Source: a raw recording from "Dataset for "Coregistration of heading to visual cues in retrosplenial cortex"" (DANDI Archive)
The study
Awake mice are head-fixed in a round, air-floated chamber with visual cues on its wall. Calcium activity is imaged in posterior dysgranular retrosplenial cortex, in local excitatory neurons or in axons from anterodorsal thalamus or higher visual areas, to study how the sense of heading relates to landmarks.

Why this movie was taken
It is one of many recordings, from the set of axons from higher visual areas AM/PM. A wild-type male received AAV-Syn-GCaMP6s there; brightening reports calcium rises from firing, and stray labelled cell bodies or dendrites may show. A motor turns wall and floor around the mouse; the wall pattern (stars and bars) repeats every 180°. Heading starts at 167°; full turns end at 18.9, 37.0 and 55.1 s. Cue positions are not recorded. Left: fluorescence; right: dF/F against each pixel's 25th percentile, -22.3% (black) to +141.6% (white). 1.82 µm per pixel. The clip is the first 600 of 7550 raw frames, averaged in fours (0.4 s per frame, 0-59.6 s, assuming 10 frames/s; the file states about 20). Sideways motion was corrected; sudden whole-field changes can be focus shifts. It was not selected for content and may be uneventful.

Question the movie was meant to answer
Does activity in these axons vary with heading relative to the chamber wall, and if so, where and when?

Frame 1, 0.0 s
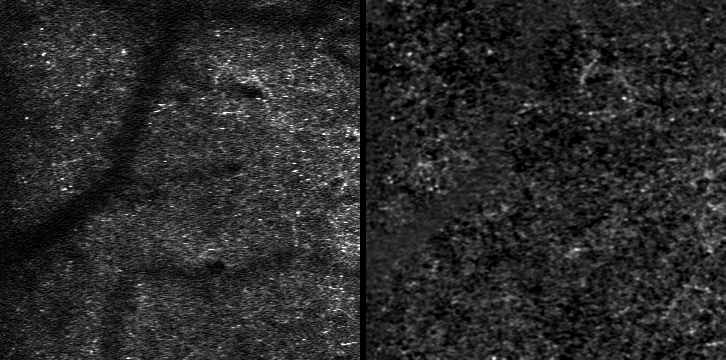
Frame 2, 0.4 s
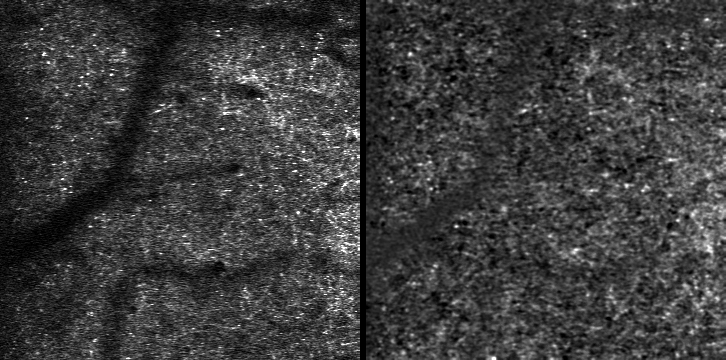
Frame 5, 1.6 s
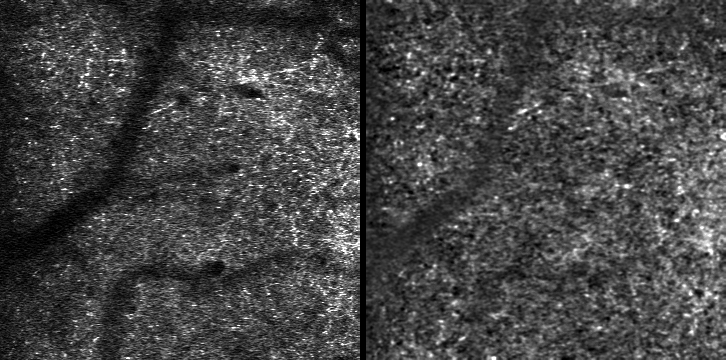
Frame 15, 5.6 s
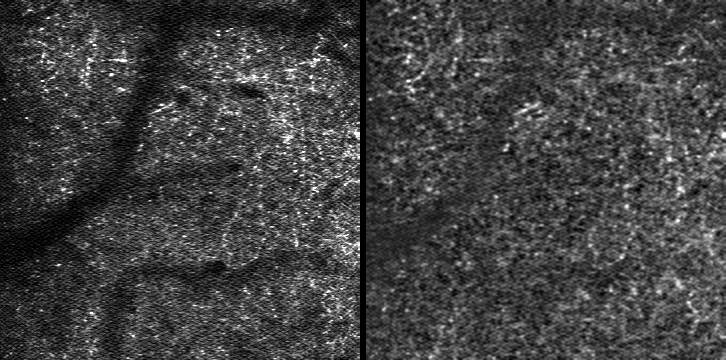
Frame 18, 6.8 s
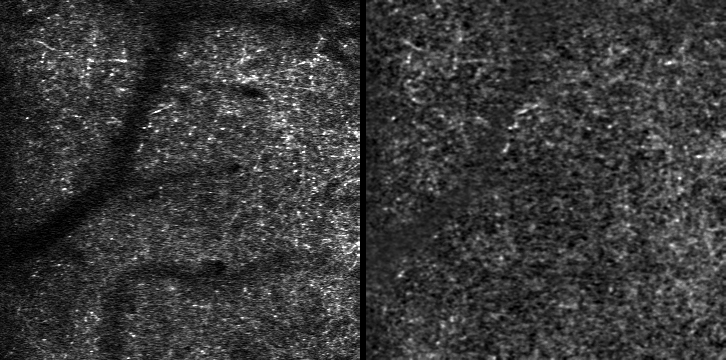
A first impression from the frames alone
Opposite headings are similar but not equivalent. The earlier analysis found higher pattern similarity at full turns than at half turns, although the visual pattern repeats each half turn. Slow drift alone would favour the shorter half-turn lag, so the direction of this difference is notable. Inference: a weak heading-specific component, an unintended chamber cue such as a seam, odour or lighting, or rotation-locked brain movement adds a once-per-turn component. Only about three turns are available.

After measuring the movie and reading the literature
Opposite-heading difference is unproven in three turns
Visual-cortex axons repeated their activity pattern every half turn in 4 of 4 recordings with a repeating wall, but an extra difference between opposite headings was seen in only 1 of 4, doubtful in another and absent in 2, and slow activity swings plus data processing may explain it.

The decisive tests cannot be run: the clip has about three turns, with no dark block, no wall rotated apart from the floor and no behavioural trace. What follows is limited to four one-minute excerpts from two mice.

The wall repeats every half turn, so axons that merely relay vision should not tell a heading from its opposite. In 4 of 4 repeating-wall movies, activity has a twice-per-turn component 2.7-3.4 times its neighbouring frequencies. This is the paper's own result: bimodal visual-axon tuning (Fig. 4 text).

The claimed difference is weaker. Undetrended, half turns are more alike than full turns in 705 (0.045 against 0.016). Detrending reverses the order, but surrogates with the once-per-turn part set to background reverse it equally (gap 0.142, observed 0.167). The ordering as reported is therefore mostly processing.

A remainder is seen in 1 of 4 movies: in 705 once-per-turn power is 1.25-1.47 times its neighbours (approximate p 0.017, uncorrected for four movies). Held-out turns decode opposite headings above surrogates in 2 of 4 movies, 705 (0.82; 0.67 after regressing shift, sharpness and brightness; p 0.002) and 703 (0.55 and 0.61; p 0.016-0.018), not in 704, the same mouse as 705, nor in 702. Signals of 705's size injected into 704 and 702 would be detected in roughly three quarters or more of trials, so their absence counts; weaker signals could be missed.

Against a heading signal in 705: a false 340° turn decodes as well as 360° (0.82 and 0.83), repeating sites peak at 340° (14 of 632 against 7), and unregressed decoding fails without one slow component (0.47) that fits 400° better than 360°. For it: decoding survives nuisance regression, where no single component abolishes it; all three turns and four quadrants decode; bright tissue shows more than vessel-rich pixels; and 703 favours 360° over 340°.

Could processing of the raw data have made it? Excerpting could: three turns barely separate slow swings from one cycle per turn, and 705 starts at the first raw frame while the others start later. Four-frame averaging and fixed 8-bit contrast are unlikely to create it. Rigid correction leaves focus shifts; measured motion and sharpness do not prefer one cycle per turn, though regressing them with brightness lowers decoding.

The nearest opened precedent is PMC7861612, where AM and PM neurons distinguish matching corridor segments. New would be the same in their axons under motor-driven rotation; this is not shown. I favour chance-aligned slow swings plus detrending (65%); the cause is inferred. A real position-like signal is put at 12%.

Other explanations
(a) Weak heading- or position-like modulation of AM/PM axons: for, the items listed against the main reading, and known position modulation in AM and PM (PMC7861612); against, absent in 2 of 4 movies including the same mouse, no 340-vs-360 specificity in 705, no significant 3 or 5 per turn. About 12%.
(b) Once-per-turn chamber cue (seam, unequal panels, odour, light): same evidence, not separable here; the chamber was cleaned between experiments. About 10%.
(c) Rotation-locked motion or defocus: residual shift SD 0.16-0.18 px; dx once-per-turn fraction 10% but 13% at 0.67 per turn; sharpness 8% vs 12% at 1.33; image structure explains 0.3% of the once-per-turn map, no more than neighbouring bins. Against this dismissal: regression lowers 705 decoding from 0.82 to 0.67. About 6%.
(d) Bright episodes at start and end, three turns apart: ratio unchanged, 1.42-1.46, when the window starts 31-93 degrees later. About 3%.
Remaining about 4%: unlisted causes.

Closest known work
Nearest opened: PMC7861612, Diamanti et al. 2021 (passages): responses in mouse V1 and six higher visual areas, AM and PM included, differ between visually matching corridor segments; weaker in passive replay, notably at rest, in V1. Same: identical views, different place. Differs: virtual corridor, cell bodies, active navigation. Left as new, if real: the same in AM/PM axons in RSC during motor-driven rotation; not established here. PMC10082791 (source, passages): same axons and cues, bimodal tuning. PMC11399390 (passages): rat POR and RSC head-direction cells become bidirectional with two identical cues, more strongly modulated by the familiar one. PMC9761682 (passages): rat RSC tuning mirrors environment symmetry. PMC6055052, PMC7544510, PMC6137817: search results only, not opened.

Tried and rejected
TESTS THE CLAIM NEEDS. Cannot be run here: decoding over all turns (clip holds 600 of 7550 frames), dark blocks, wall against floor rotation, behaviour regressors. Run: surrogates, decoding, false turn lengths, nuisance regression, injection, replication.
Alternating half-turn partition: rank 1 of 10 after cubic detrending in 705, 703 and 713, rank 2 in 704 and 6 in 702, but detrending favours alternation; undetrended ranks 4-10, biased the other way.
Log-fit z scores (up to 6.7-8.9 for 705 once-per-turn) understate the null spread.
Site counts: odd-tuned 2-3 of 284-426 per dual-cue movie, chance level; even-tuned 8-50.
Injection into surrogates: at 0.5 of the even amplitude decoding detects it in 73-79% of trials in 704 and 702, at 0.7 in 95-96%, at 0.3 only 22-40%. 705's excess is equivalent to about 0.57, so 704 and 702 would probably have shown it; a weaker signal could be missed.
Earlier single-component claim narrowed: dropping five components gave 0.69 in 704, 0.76 in 703, 0.32 in 702, so three-turn decoding is unstable.

